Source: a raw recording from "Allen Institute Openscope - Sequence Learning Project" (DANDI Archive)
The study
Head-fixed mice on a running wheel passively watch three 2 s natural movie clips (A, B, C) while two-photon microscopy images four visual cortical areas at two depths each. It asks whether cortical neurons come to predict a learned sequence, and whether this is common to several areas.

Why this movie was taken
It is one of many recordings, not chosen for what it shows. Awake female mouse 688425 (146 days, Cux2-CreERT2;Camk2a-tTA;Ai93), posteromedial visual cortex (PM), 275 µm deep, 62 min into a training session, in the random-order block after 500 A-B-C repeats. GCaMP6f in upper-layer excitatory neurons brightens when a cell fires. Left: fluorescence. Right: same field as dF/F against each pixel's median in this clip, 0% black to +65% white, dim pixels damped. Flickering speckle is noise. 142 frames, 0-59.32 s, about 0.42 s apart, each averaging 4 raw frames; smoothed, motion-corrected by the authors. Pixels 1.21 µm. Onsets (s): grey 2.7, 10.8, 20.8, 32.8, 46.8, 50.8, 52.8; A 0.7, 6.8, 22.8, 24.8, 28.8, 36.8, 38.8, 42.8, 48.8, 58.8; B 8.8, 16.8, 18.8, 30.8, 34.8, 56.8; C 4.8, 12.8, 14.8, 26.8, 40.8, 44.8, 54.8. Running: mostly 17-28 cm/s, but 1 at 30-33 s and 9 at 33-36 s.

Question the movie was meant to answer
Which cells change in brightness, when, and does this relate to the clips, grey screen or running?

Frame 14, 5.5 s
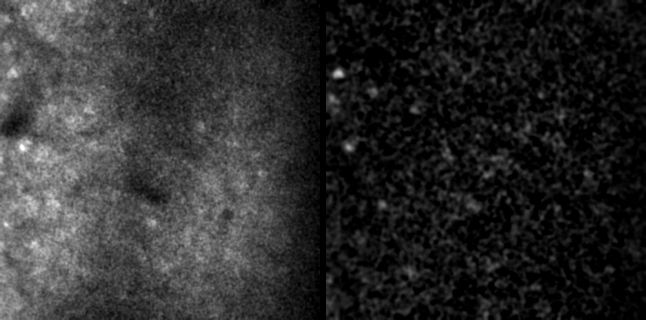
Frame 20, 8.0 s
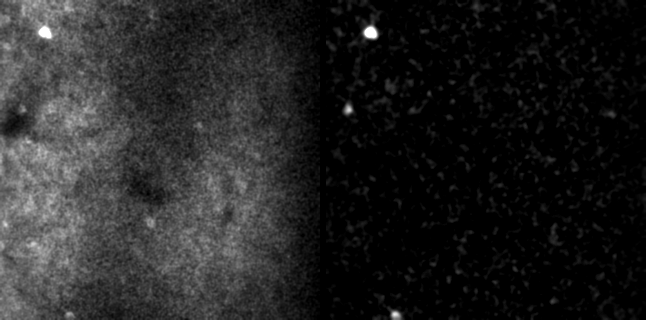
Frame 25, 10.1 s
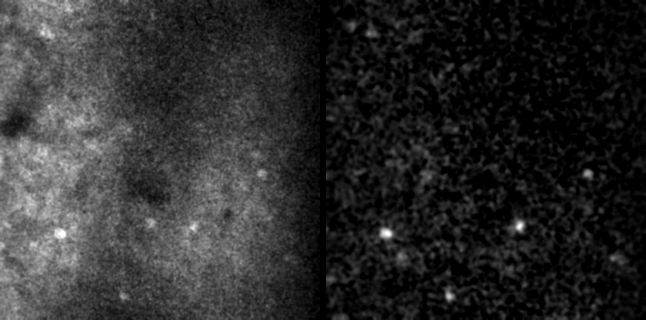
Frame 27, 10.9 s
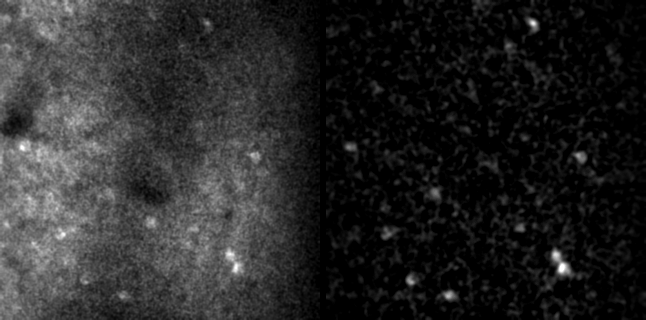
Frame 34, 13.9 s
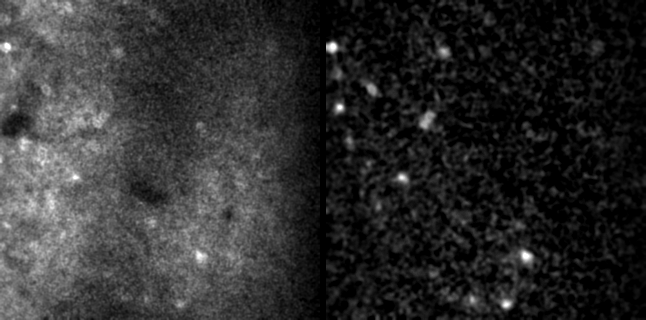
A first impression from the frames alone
Two neurons fire in fixed order during grey, then stop doing so. Frames: the soma below the vessel fires 1.0-1.3 s into four grey periods (3.8, 11.8, 21.9, 34.1 s), and the vessel-side neuron peaks about 1.8-1.9 s in for the first three (4.6, 12.6, 22.7 s). The second cell is also active in the grey at 0.0 s. The preceding clips were A, B and B, and the next were C, C and A, so neither neighbour alone sets the timing. Both are silent in the last three grey screens, one of which directly followed another grey screen. Inference: the pair could mark elapsed time since movie offset, a delayed rebound, or expectation of the next 2 s onset. Slow after-effects or chance selection among many cells could also do this.

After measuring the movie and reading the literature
Two grey-screen neurons whose firing order is not fixed
In a one-minute clip, two brain cells in a mouse's visual cortex lit up for several early grey screens but not the last three; their "fixed order" is seen only in when they peak, in three of eight greys, and not in which starts first.

Tests that limit this report come first. The other greys of this block, a pre-training clip and pupil size are not available. A test for slow, run-like responsiveness came out against a general claim: in this mouse's other grey clip, six grey-preferring cells lose the effect (p=0.118) once repeated greys are removed. It stays marginal for the chosen pair (p=0.049, post hoc).

The grey responses are real. Each of the two neurons fires in 4 of 8 greys. About three quarters of each cell's signal before 36 s lies in grey, a quarter of the time. Among 198 cells the soma survives family-wise correction (0.032) and the vessel cell is borderline (0.052), while the field as a whole shows no excess of grey cells. Both are silent in the last 3 of 3 greys in both panels.

The "fixed order" is weaker. Both fire in 3 of 8 greys; in one the vessel cell is bright with the soma silent, in another the soma fires alone. Peaks are ordered in 3 of 3 shared greys, at about 1.0 and 1.9 s. Onsets are not: by a noise threshold the vessel cell is first in 2 of 3, by a 12% threshold first in 2 and tied in 1, and by half-peak one each way and one tie. The vessel cell stays up until the next clip and its peak pixels clip. A short response beside a sustained one gives ordered peaks without a clock. Random triplets of clip trials give one or two equally consistent cells.

Could processing have made it? Averaging four raw frames limits order to about 0.4 s, and clipping blurs peak time. Neither makes grey-locked cells appear or vanish, and the left panel, which has no baseline division, agrees. Excerpting matters most: one minute with eight greys can make intermittent firing look like a stop, and three other cells show the opposite pattern. Image position and brightness are stable, though later blocks correlate slightly less.

Seen: tuning of two cells, dissociation, unfixed onset order, late silence. Untested: why they fall silent; arousal, longer stimulus history, intrinsic gain and simple unreliability remain open. Late running (19-23 cm/s) is close to early (23-28). Timing and expectation are not supported, but not excluded.

Nearest paper opened: PMC10849505, mouse V1 cells active early in grey and ramping late, before and after training. What is left is one PM example of a known kind of response.

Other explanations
1. Elapsed time or expectation of the next 2 s onset (about 5%). For: repeated vessel-cell peak near 1.9 s. Against: it starts at 0.14-0.24 s, is sustained and clipped, and disappears while the 2 s rhythm continues. The deciding test (longer grey, many greys) fails for lack of data: the only double grey here is silent.
2. Dependence on preceding clip (about 10%). Silent greys follow C, A, grey; active follow A, B, B (and B for the soma). Against: A precedes an active (2.7 s) and a silent (50.8 s) grey. In rec_16015342 a grey after C is accompanied by activity in 5 of 6 grey cells, but 2 of these already read 47-48% in the frame nominally just before onset, so that is weak evidence. Longer history untested.
3. Running or arousal as cause of the loss (about 15%). The animal stopped at 30-33 s and ran 9 cm/s at 33-36 s, when the vessel cell failed. Late speed 19-23 against early 23-28 cm/s: close, not equal. The soma fired in the slow period. Pupil not available.
4. Focus, motion or bleaching (<5%). Shifts <=0.1 px, mean intensity 67-71; but block correlations fall slightly (0.95 to 0.92-0.93) in the later blocks, so a small axial shift is not ruled out.
5. Chance selection and unreliable firing (about 35% as the whole account of the late silence). 3 of 198 ROIs fire in all three shared greys with small spread; random A, B or C triplets give 1.1-1.6 such cells on average, up to 7. Three other cells show the reverse, firing in at least 2 of the last 3 greys, as chance or turnover would give.

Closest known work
Nearest: PMC10849505 (opened, passages read). Mouse V1 L2/3 two-photon, sequence learning. Same: different cells active about 300 ms into grey and ramping toward its end; the anticipatory-looking ramp exists before training and did not change significantly. Differs: V1, gratings, 800 ms grey at a fixed place, trial averages. Left as new: only a PM example with natural clips and random-order 2 s greys, single trials, two cells.
PMC9481246 (opened, passages): similarity of movie responses falls with pupil and running change. Differs: Neuropixels, movies.
PMC8397750 (opened, passages): V1 movie episodes fixed in time, unstable in gain. Differs: weeks.
PMC6458908 and PMC12094227: abstract openings only, not opened; infraslow dynamics in prefrontal cortex, and absent omission spiking in visual cortex.

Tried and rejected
Slow run-like responsiveness as a general feature: dropped after a check. With repeated stimuli removed, main C cells p=0.001 when cells are shuffled independently but 0.089 when trials are shuffled jointly; main B 0.853, A 0.135; rec_16015342 C <0.001 and 0.034, B 0.098, A 0.123, grey 0.118. Drift and bleaching. Running alone. Label permutation with family-wise control, circular shift. Onset versus peak order. Clipping and chance latencies. Tracking cells to the previous day's clip (shift -3,-30 px, r=0.81): no grey, identity uncertain, not used. Registration to the 175 µm plane r=0.26: different depth, no matching.
Not possible here: other greys of this block, pre-training clip, pupil, unclipped data.

